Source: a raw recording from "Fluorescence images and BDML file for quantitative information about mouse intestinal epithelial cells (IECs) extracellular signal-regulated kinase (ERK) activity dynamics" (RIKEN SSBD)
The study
Mouse small-intestinal organoids expressing EKAREV-NLS, a nuclear FRET sensor of ERK activity, were imaged before and after EGFR and/or ErbB2 inhibitors. The baselines here cover one Apc-delta716 adenoma-derived organoid and two normal organoids given the Wnt activator CHIR99021.

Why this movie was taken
It is the baseline before EGFR plus ErbB2 inhibitors for one normal organoid in Matrigel, after 24 h in EGF/Noggin/R-spondin medium with 5 µM CHIR99021. No drug is added during the movie, and the post-drug run is not included. Two-photon imaging (840 nm). Left, grey: sensor brightness (CFP+FRET), showing nuclei. Right: FRET/CFP ratio, blue (0.81, lower ERK activity) to red (1.64, higher), dimmed by brightness; colours do not compare between movies. Top: maximum projection of 15 planes 4 µm apart, ratio from the brightest plane. Bottom: plane 6 alone. Five frames, 60 s apart, 0 to 4.0 min; 0.497 µm/pixel. Lightly smoothed, drift not corrected. Channel order is inferred, and colour outside nuclei does not report ERK.

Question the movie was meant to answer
Before any inhibitor, what is the ERK sensor ratio in individual nuclei, does it differ between them, and does it change over 4 min?

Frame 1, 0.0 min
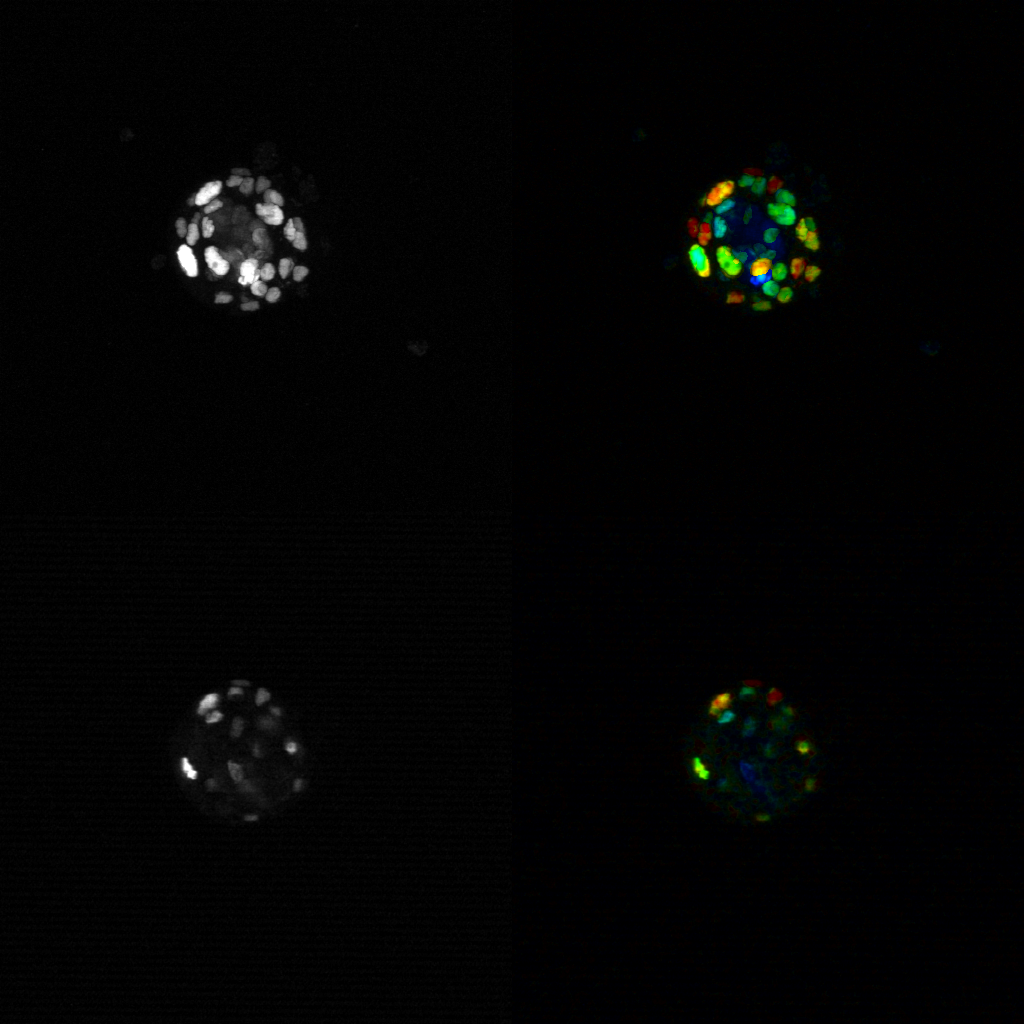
This is a small, roughly spherical organoid of normal mouse intestinal epithelium, about 70 µm across. Its nuclei form a shell around a centre that is probably lumen. Each cell carries EKAREV-NLS in its nucleus: when ERK phosphorylates the sensor's substrate segment, the sensor folds and FRET rises, so the FRET/CFP ratio reports the local balance of ERK against phosphatases. ERK is fed mainly by ErbB receptors through Ras, Raf and MEK. EGF in the medium engages EGFR, while CHIR99021 inhibits GSK3 and stabilises β-catenin, mimicking strong Wnt signalling. In related organoid work, ErbB2 sustains a steady ERK level, EGFR drives pulses, and Wnt activation strengthens the EGFR contribution. This baseline shows what the later inhibitors would act on.

At the start, the cells do not share one ERK level. High-ratio nuclei sit beside intermediate ones, and a few are low, even among close neighbours that share the medium, so the differences probably arise within cells or from local signals. A single frame cannot separate pulses from stable differences. Nuclear brightness also varies, mostly reflecting sensor amount and depth. The dim, low-ratio core and the bright, irregular low-ratio body by the inner wall may be luminal material or dying cells, so I would not read them as ERK-low cells.

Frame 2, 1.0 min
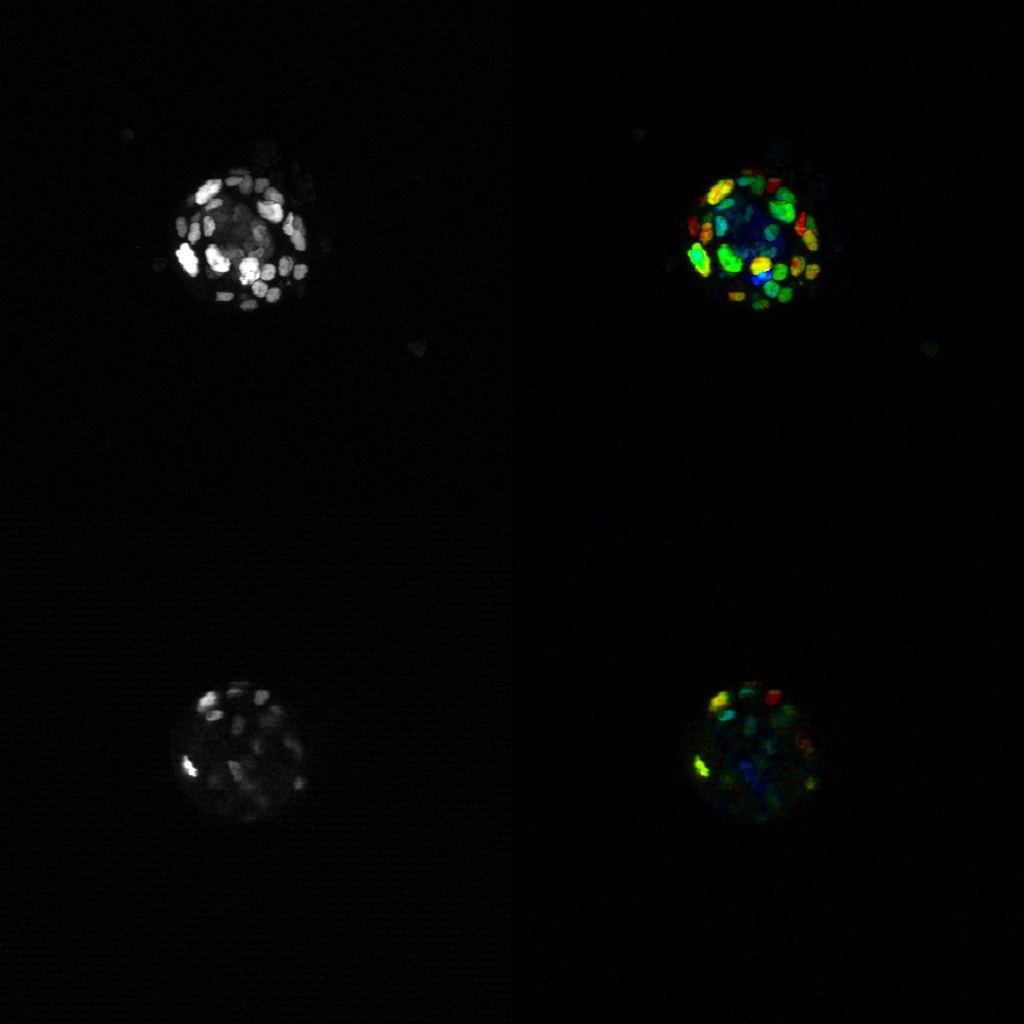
Most cells hold the ERK level they had a minute ago, so the differences between neighbours outlast at least one sampling interval. High-ratio nuclei at the upper rim and outer left wall stay high beside intermediate and low ones. This fits ERK activation and phosphatase removal staying near balance in each cell, though one minute cannot distinguish a lasting set point from a slow pulse.

Several nuclei read modestly lower, by about 0.05 to 0.08 in ratio, including the large one at the upper left, the one just inside the outer left wall, the one beside the low-ratio body and one at the bottom edge. ERK may have eased slightly there. Sensor brightness across the organoid does not fall, so bleaching is an unlikely cause, but noise or a different sampled depth remains possible.

One right-wall nucleus goes from intermediate (about 1.4) to the top of the displayed range, the clearest opposite change. A pulse beginning there is possible, but its centre also moves about 3 µm along the wall while the tissue around it moves less than 1 µm, and the bright nucleus there fades from the single plane. Tissue movement may therefore have exposed a different nucleus or depth.

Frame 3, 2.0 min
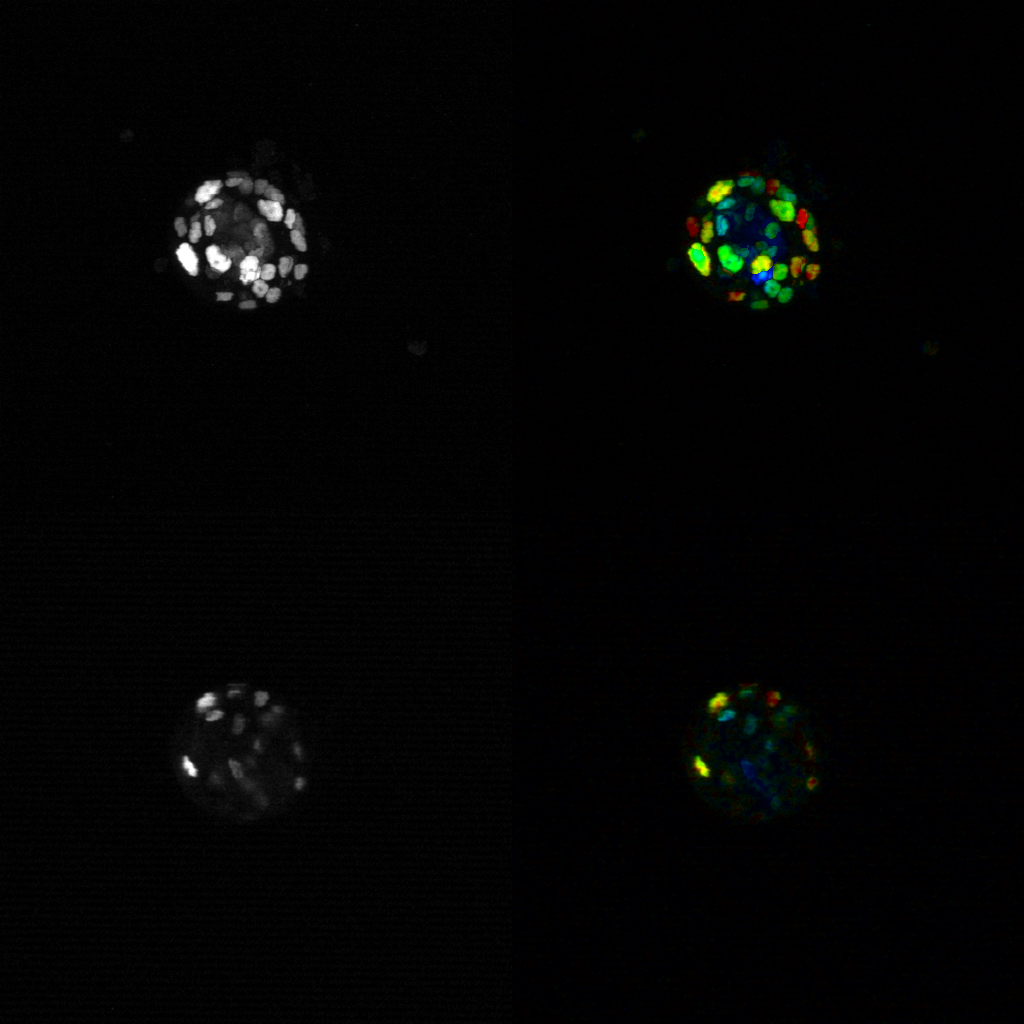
The cells mostly keep their separate ERK levels for another minute: high-ratio nuclei on the outer left wall, and most of those at the upper rim, still sit near intermediate and low ones. The right-wall nucleus that read high at 1.0 min stays high, so single-frame noise is less likely there, but it has shifted again along the wall, so its identity and depth remain uncertain and I would not yet call it a pulse.

Small changes now go both ways. The cell just inside the outer left wall shows the clearest fall, from about 1.5 to 1.4 after a smaller drop the minute before, at steady sensor brightness, so phosphatases may be outpacing ERK there. The nucleus beside the low-ratio body also slips again. The large upper-right nucleus rises, from about 1.20 to 1.28, as do the one at the lower left edge and, slightly, the outer one of the lower-right pair; its inner partner barely changes. Opposite shifts argue against a medium-wide change; they could reflect local shifts between ERK and phosphatase activity, or slight depth changes.

The large, very bright left-wall nucleus has a lower-ratio centre than rim in the projection but reads more evenly in the single plane, where it is dimmer. Detector saturation could produce that, so it is not evidence of ERK zones within one nucleus.

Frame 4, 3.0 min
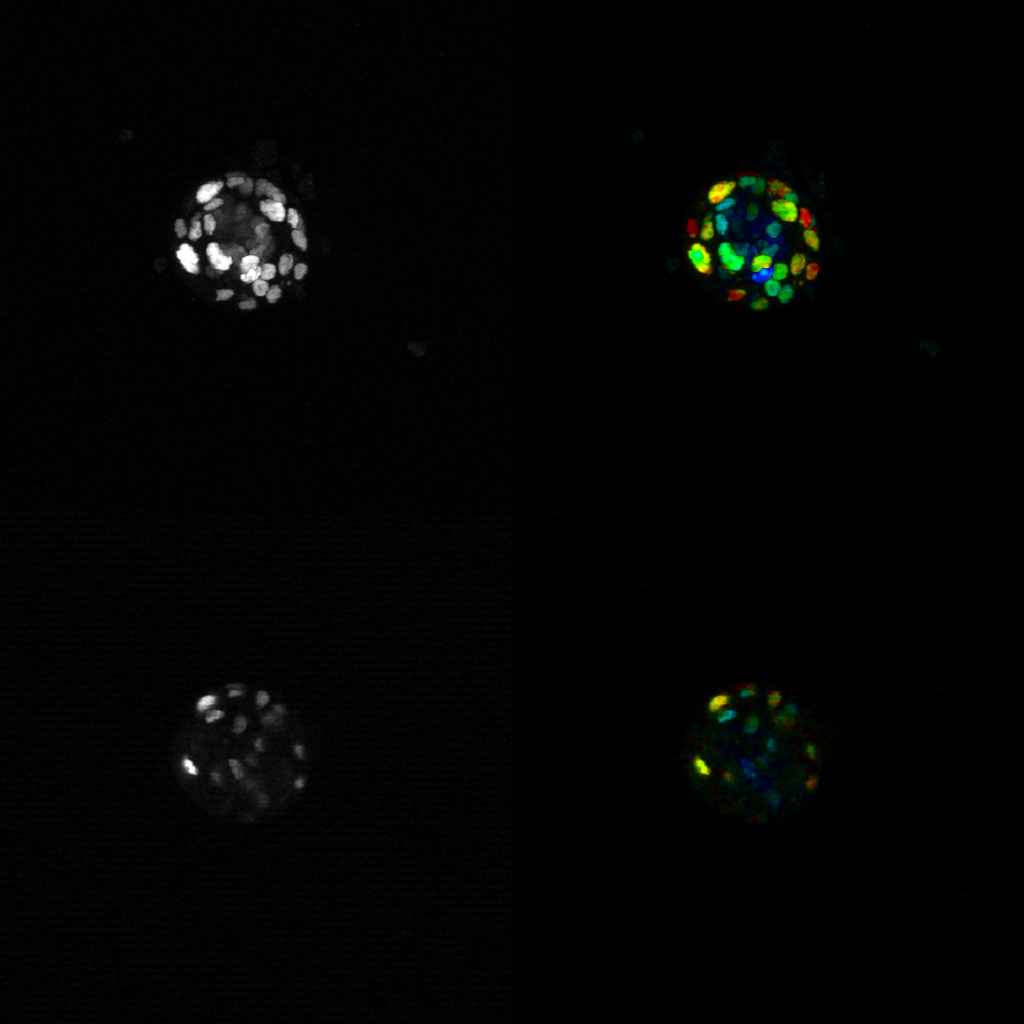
The cells mostly keep distinct ERK levels after three minutes. The high-ratio nuclei on the outer left and upper right walls stay high, while inner left-wall cells stay low. This persistence favours differences that last minutes over second-scale fluctuation, but it cannot exclude pulses, which last 20 to 30 min in a mammary epithelial line given low EGF (PMC6387119).

The sharpest change is a fall in an upper-rim nucleus, from about 1.6 to 1.4, following a patchy start at 2.0 min. ERK may be dropping there as phosphatases outpace it. Its brightness and place in the single plane hold, but the two views share that plane here and so do not confirm each other, and another high-ratio nucleus is emerging beside it. The tissue may therefore have slid to expose a different nucleus.

Modest changes elsewhere go both ways. The outer cell of the lower-right pair rises for a second minute, to about 1.56, while its inner neighbour slips; the large upper-right nucleus also edges up again. The nucleus beside the low-ratio body continues down. The lower left edge nucleus rises a second time, near noise, and the bottom one reverses its earlier dip, so that dip was probably fluctuation.

No change spreads between neighbours, so I see no ERK wave.

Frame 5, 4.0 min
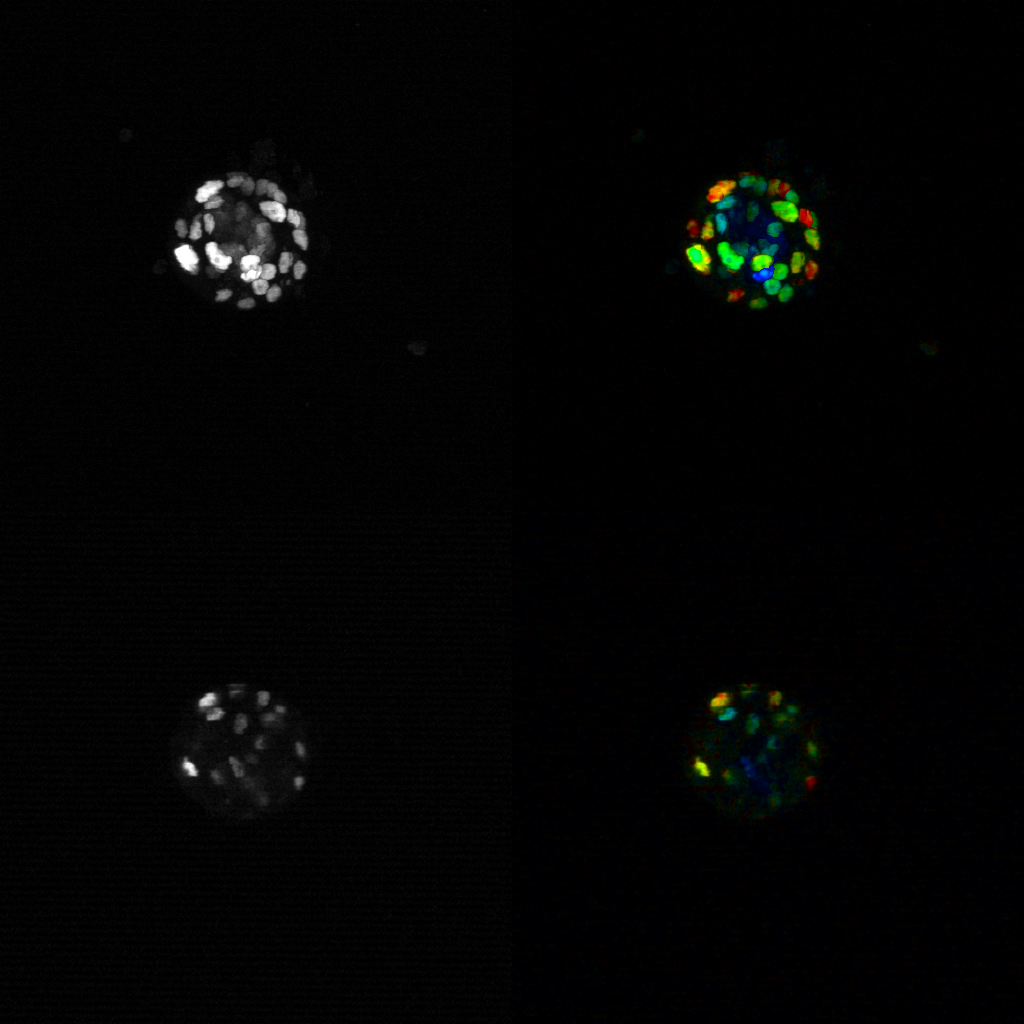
One cell may have raised its ERK activity in the last minute: the large upper-left nucleus, which had dipped at 1.0 min, climbs from about 1.44 to 1.52 in the projection and by about half as much in the single plane. That returns it to its opening level, so it could be recovering from a dip or beginning a pulse. Its single-plane outline also shifts, so a depth change remains possible. Its inner neighbour stays low, so any rise is local.

The two lower-right neighbours now diverge. The inner one falls from about 1.44 to 1.35, among the largest drops of this minute, while the outer one holds its gain at about 1.58 and reaches the top of the displayed range in the single plane. ERK input may exceed phosphatase removal in one and lag in the other, although the outer nucleus also brightens in the single plane, a sign that more of it has moved into focus.

The nucleus midway down the right wall shows its first clear fall in the projection, and the large upper-right one eases slightly after rising. The upper-rim nucleus stays near its lowered level, and the lower-left one stays high.

Across four minutes, the cells mostly keep different ERK levels, with small, unsynchronised shifts and no visible wave. That is too short to separate slow pulses from stable set points, or EGFR from ErbB2 input.

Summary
In this normal organoid, a shell of epithelial cells surrounds a probable lumen. ErbB receptors feed Ras, Raf, MEK and ERK while phosphatases oppose them, and EKAREV-NLS reports the balance in each nucleus. EGF supplies receptor ligand, and CHIR99021 mimics strong Wnt signalling.

At 0.0 min, the cells already hold different ERK levels although they share one medium, and most keep their rank to 4.0 min. Against this background, individual cells drift separately. A cell just inside the outer left wall falls from about 1.6 to 1.4 by 2.0 min and stays there. An upper-rim nucleus falls by a similar amount between 2.0 and 3.0 min, but another nucleus may have slid into its place. A right-wall nucleus reads high from 1.0 min, with the same doubt. The large upper-left nucleus dips at 1.0 min and recovers at 4.0 min.

The outer lower-right cell climbs from 2.0 min and reads high at 4.0 min, while its inner neighbour declines. ERK input may be outpacing phosphatases in one cell and falling behind in the other. No change sweeps through the epithelium.

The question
The movie answers partly. Before any inhibitor, nuclei read from about 1.0 to at least 1.64, the top of the display, with many intermediate, some high and fewer low. These are estimates from the display scale, and nuclei at its ceiling could change unseen. Cells clearly differ, as every frame shows, even between adjacent nuclei in plane 6, so projection alone does not create the differences.

Most ratios change little: the average of 21 followed nuclei goes only from 1.34 to 1.32, and 13 of them end within 0.1 of where they began. The best candidate changes are the inner-left fall (0.0 to 2.0 min), the lower-right rise with its neighbour's fall, the steady decline beside the low-ratio body (1.49 to 1.29) and the upper-left dip and recovery. A second CHIR99021 baseline organoid shows drifts of similar size, so they look like ordinary baseline variation. Depth drift is the main limit. Sensor brightness is steady, which argues against bleaching. Five frames cannot separate slow pulses from stable set points, or EGFR from ErbB2 input.

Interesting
1. Some outer-wall nuclei read higher than nuclei just inside them, most clearly at the upper left in plane 6 (about 1.45 against 1.05). Basal cells might receive more ligand or matrix signal, or inner cells might be differentiating or shedding. Confidence is low: across the whole organoid the trend is weak, and the lower-right pair starts the other way round. Luminal autofluorescence is too dim in that plane to explain the upper-left pair. Membrane and lineage markers with background-corrected 3D ratios would test this.

2. The nucleus touching the bright low-ratio body falls in every frame. If the body is a dying cell, this could be the tail of an ERK pulse, since apoptotic cells trigger ERK waves in human colon organoid monolayers (PMC9499537). Confidence is low, because two other neighbours of the body stay flat, cells far from it fall as much, and overlapping or saturated signal could also lower the ratio. A caspase reporter and longer imaging would test it.

3. A few nuclei are much larger and brighter than the rest, about 95 to 115 µm² in projection against 30 to 55 µm² for most. They could be in G2, polyploid, flattened or high sensor expressers. The size difference is clear, its cause is not. DNA content, a cell-cycle reporter and unsaturated 3D volumes would distinguish these.

